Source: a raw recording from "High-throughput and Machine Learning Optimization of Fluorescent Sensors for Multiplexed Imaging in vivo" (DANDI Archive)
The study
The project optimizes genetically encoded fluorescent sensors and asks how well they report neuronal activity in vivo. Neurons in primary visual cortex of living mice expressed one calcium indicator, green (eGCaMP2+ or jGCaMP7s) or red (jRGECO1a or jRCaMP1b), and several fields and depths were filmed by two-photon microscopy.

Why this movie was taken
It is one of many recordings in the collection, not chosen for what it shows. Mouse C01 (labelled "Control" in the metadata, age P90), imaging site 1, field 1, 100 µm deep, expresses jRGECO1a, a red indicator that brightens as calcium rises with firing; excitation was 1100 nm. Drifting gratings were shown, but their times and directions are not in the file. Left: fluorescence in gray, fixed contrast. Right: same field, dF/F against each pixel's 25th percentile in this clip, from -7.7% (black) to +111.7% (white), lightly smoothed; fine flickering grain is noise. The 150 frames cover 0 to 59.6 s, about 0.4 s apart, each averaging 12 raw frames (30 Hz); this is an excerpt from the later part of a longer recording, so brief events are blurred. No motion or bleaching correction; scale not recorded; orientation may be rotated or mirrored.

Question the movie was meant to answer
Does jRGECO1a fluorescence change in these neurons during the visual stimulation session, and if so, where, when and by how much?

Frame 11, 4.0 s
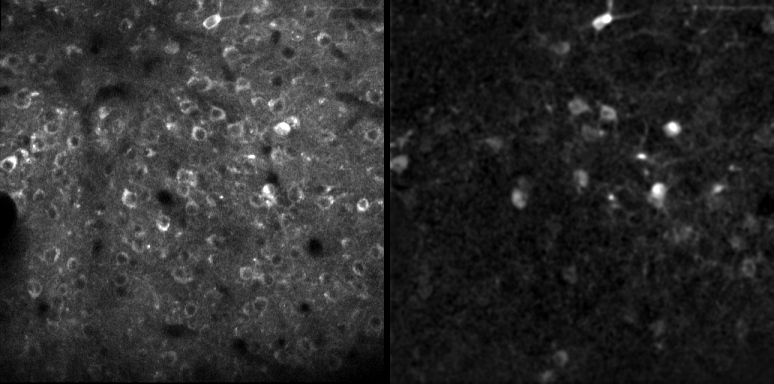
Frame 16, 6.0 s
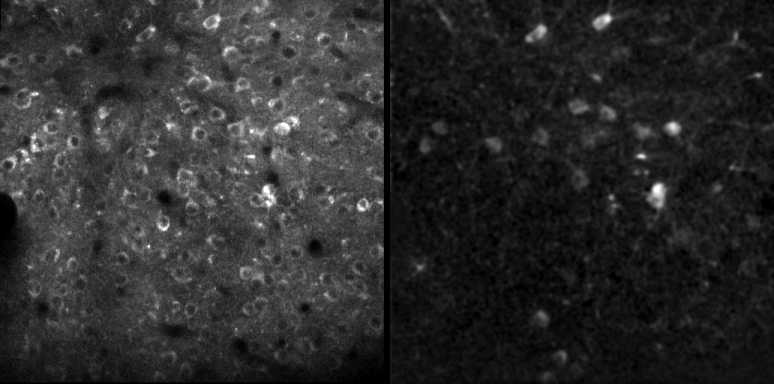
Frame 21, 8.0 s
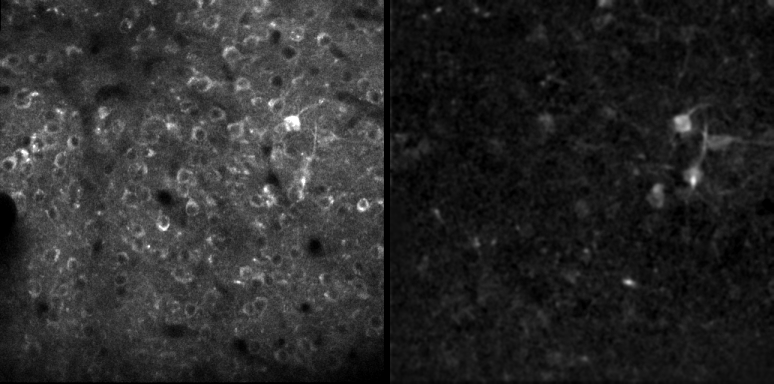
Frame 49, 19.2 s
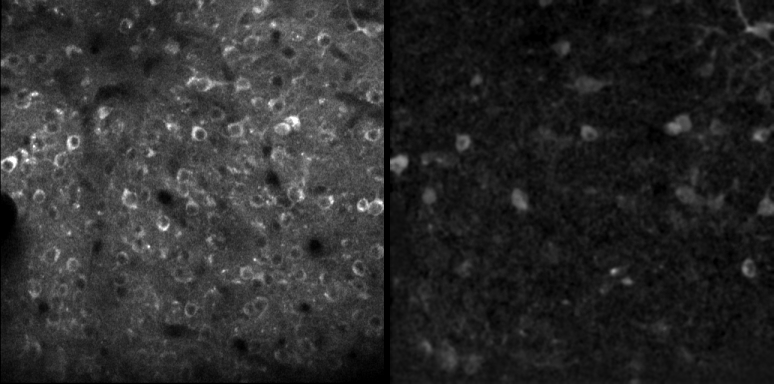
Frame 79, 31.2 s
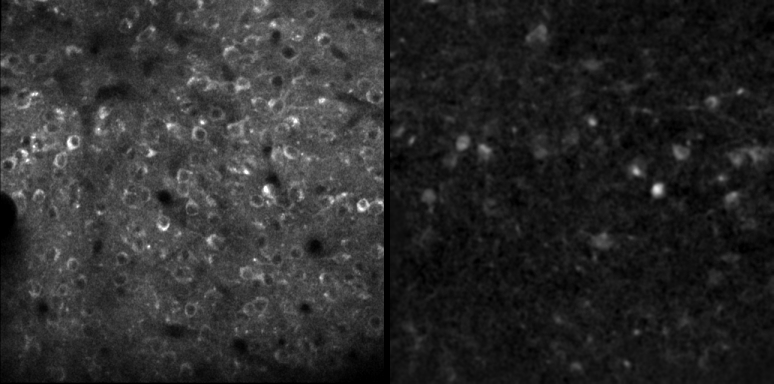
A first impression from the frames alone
A four-step sequence of neuronal ensembles on an 8 s clock that returns after 32 s. Seen: different cell sets light at about 8 s steps, and sets 32 s apart share members. The upper-edge neuron and round vessel-side soma are bright at 4.0 and 35.6 s, the outlying neuron and long curved process at 11.6 and 44.0 s, the branching corner neuron at 20.4-22 and 52.4-54.4 s, and the vessel-side soma with its neighbouring spot at 28.8-30.4 and 59.6 s. Established: V1 neurons are often orientation tuned. Inference: the stimulus sequence can be partly recovered from activity alone although its log is missing. Four stimuli, or eight directions with the same orientation every 32 s, would both fit.

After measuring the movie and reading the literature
Visual neurons follow an 8-second grating schedule
In this one-minute film of mouse visual cortex, different groups of neurons light up every 8 seconds and partly the same groups return 32 seconds later, as expected if a standard series of drifting gratings shows the same orientation again half a series later.

Three deciding tests could not be run: there is no stimulus log, no unstimulated film of these sensors, and no access to the full recording. The cause of the pattern is therefore inferred.

Neurons in mouse visual cortex often respond to a narrow range of grating orientations. If gratings come in a fixed order, different cells should light in turn, and opposite directions of one orientation should call up overlapping sets. The first reader saw sets changing every 8 s and returning after 32 s.

The observation holds in this movie. The picture is stable. Rises concentrate 4.0-4.8 s into an 8 s cycle counted from the first raw frame of the recording, and a scan of periods peaks at 7.9 s. Among long lags, population similarity is highest at 32 s. Of the 105 ways to pair eight bouts, the 32 s pairing ranks first by correlation and by shared cells, whether regions are chosen by activity (142) or from the mean image (165), though 0.0095 is the lowest P possible. Of 70 regions active in both passes, 47 keep their slot, against a quarter by chance. But 23 change slot, 42 of 142 respond in one pass only, and 365 of 890 large rises fall in the blank half. The first pair of bouts correlates poorly (0.03), and the vessel-side soma answers in two slots.

The other movies support the clock more than the 32 s return. The 8 s rhythm appears in four of five, all from a second mouse, and is absent at the second site in the same mouse. The 32 s return reaches P<0.05 in three of five with activity-chosen regions, uncorrected, but in none of the four jRCaMP1b films with mean-image regions, and only with a near-zero correlation in the fifth. I claim it for one movie.

Processing cannot make the cycle: averaging 12 frames blurs onsets by 0.4 s, but no step has an 8 or 32 s period. The excerpt limits the test to four pairs.

The explanation is ordinary. The eLife 2016 paper on these sensors (PMC4846379) used 4 s gray and 4 s grating, eight directions, 40 trials in 320 s, and reported orientation-tuned transients stable across trials. This recording lasts 321 s. I infer the same protocol in a fixed order. The reader's idea that the schedule can be partly recovered holds for trial timing and a four-slot cycle. Four stimuli or eight directions cannot be separated here, and neighbouring orientations were not measurably more alike than orthogonal ones (P=0.27). No paper for this dataset was found. What remains new is an annotation of an archive file.

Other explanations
(a) Four stimuli on a 32 s loop: not separable in a 60 s clip. Median partner-bout amplitude ratios were 0.37-0.44 among strong responders (n=23, 18, 13), which direction preference or trial variability would both give. About 15%.
(b) Spontaneous internally timed ensembles: against, an 8 s rhythm in 5 of 6 movies from two mice at a consistent phase of the recording clock. No unstimulated control. About 3%.
(c) Light leak, motion or neuropil: against, no drift, different cells in different bouts, survives neuropil subtraction, ROI de-duplication (124 ROIs) and mean-image ROIs. About 1%.
(d) Chance: first of 105 pairings by two measures and two ROI sets, but P can go no lower than 0.0095 with eight bouts. About 1%.
(e) Rotational 45 degree order: neighbours versus orthogonal -0.18 versus -0.26, P=0.27, no consistent sign elsewhere: cannot tell.

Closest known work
Nearest: PMC4846379 (passages opened; eLife 2016). Same: sensors, mouse V1, two-photon at 1040/1100 nm, eight directions 45 degrees apart, 4 s blank + 4 s grating, 5 trials each, 40 trials in 320 s; transients stable across trials and orientation-tuned (text citing Figure 3b). Different: schedule known. Left as new: only that trial phase and a four-slot cycle can be read from this unlabelled archive clip.
PMC6181368 (passages opened): jRGECO1a transgenic mice, eight directions, tuned responses with five single trials overlaid (Figure 3b caption); differs in expression method and known stimulus.
PMC4040453 (passages opened): V1 populations of 95-144 cells, eight directions, 3 s stimulus + 5 s blank, direction decoding; differs in OGB dye and known sequence.
PMC10441480 (passages opened): eGCaMP2+ sensor; no matching experiment found.

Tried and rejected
Drift, duplicates, saturation: none found. Neuropil, double-counted ROIs and activity-based ROI choice: the main-movie result survives each. Replication of the 32 s return with mean-image ROIs: failed in all four jRCaMP1b films, where few cells respond (9-18 activity ROIs). Phase test in those films: the predicted 4.0 s window ranked 3rd, 4th, 4th and 12th of 20; the best start was 4.8-5.2 s, plausibly the slower indicator. Rotational order: not significant. Blank-half control, main movie: activity ROIs still give a weaker 32 s similarity (0.06 versus -0.20, exact P=0.0095), probably decay of the previous response, while mean-image ROIs do not (P=0.16); so it is not a clean negative control. The permutation P values for the 8 s phase in a check ignore serial correlation; the period scan is the safer evidence. Four stimuli versus eight directions: not possible in less than 64 s.

Processing: averaging 12 raw frames, resizing and a per-pixel percentile baseline cannot create an 8 or 32 s cycle; averaging blurs onsets by 0.4 s. The excerpt limits the test to eight bouts and four pairs, and dF/F was recomputed from the contrast-scaled left panel, so percentages are approximate.

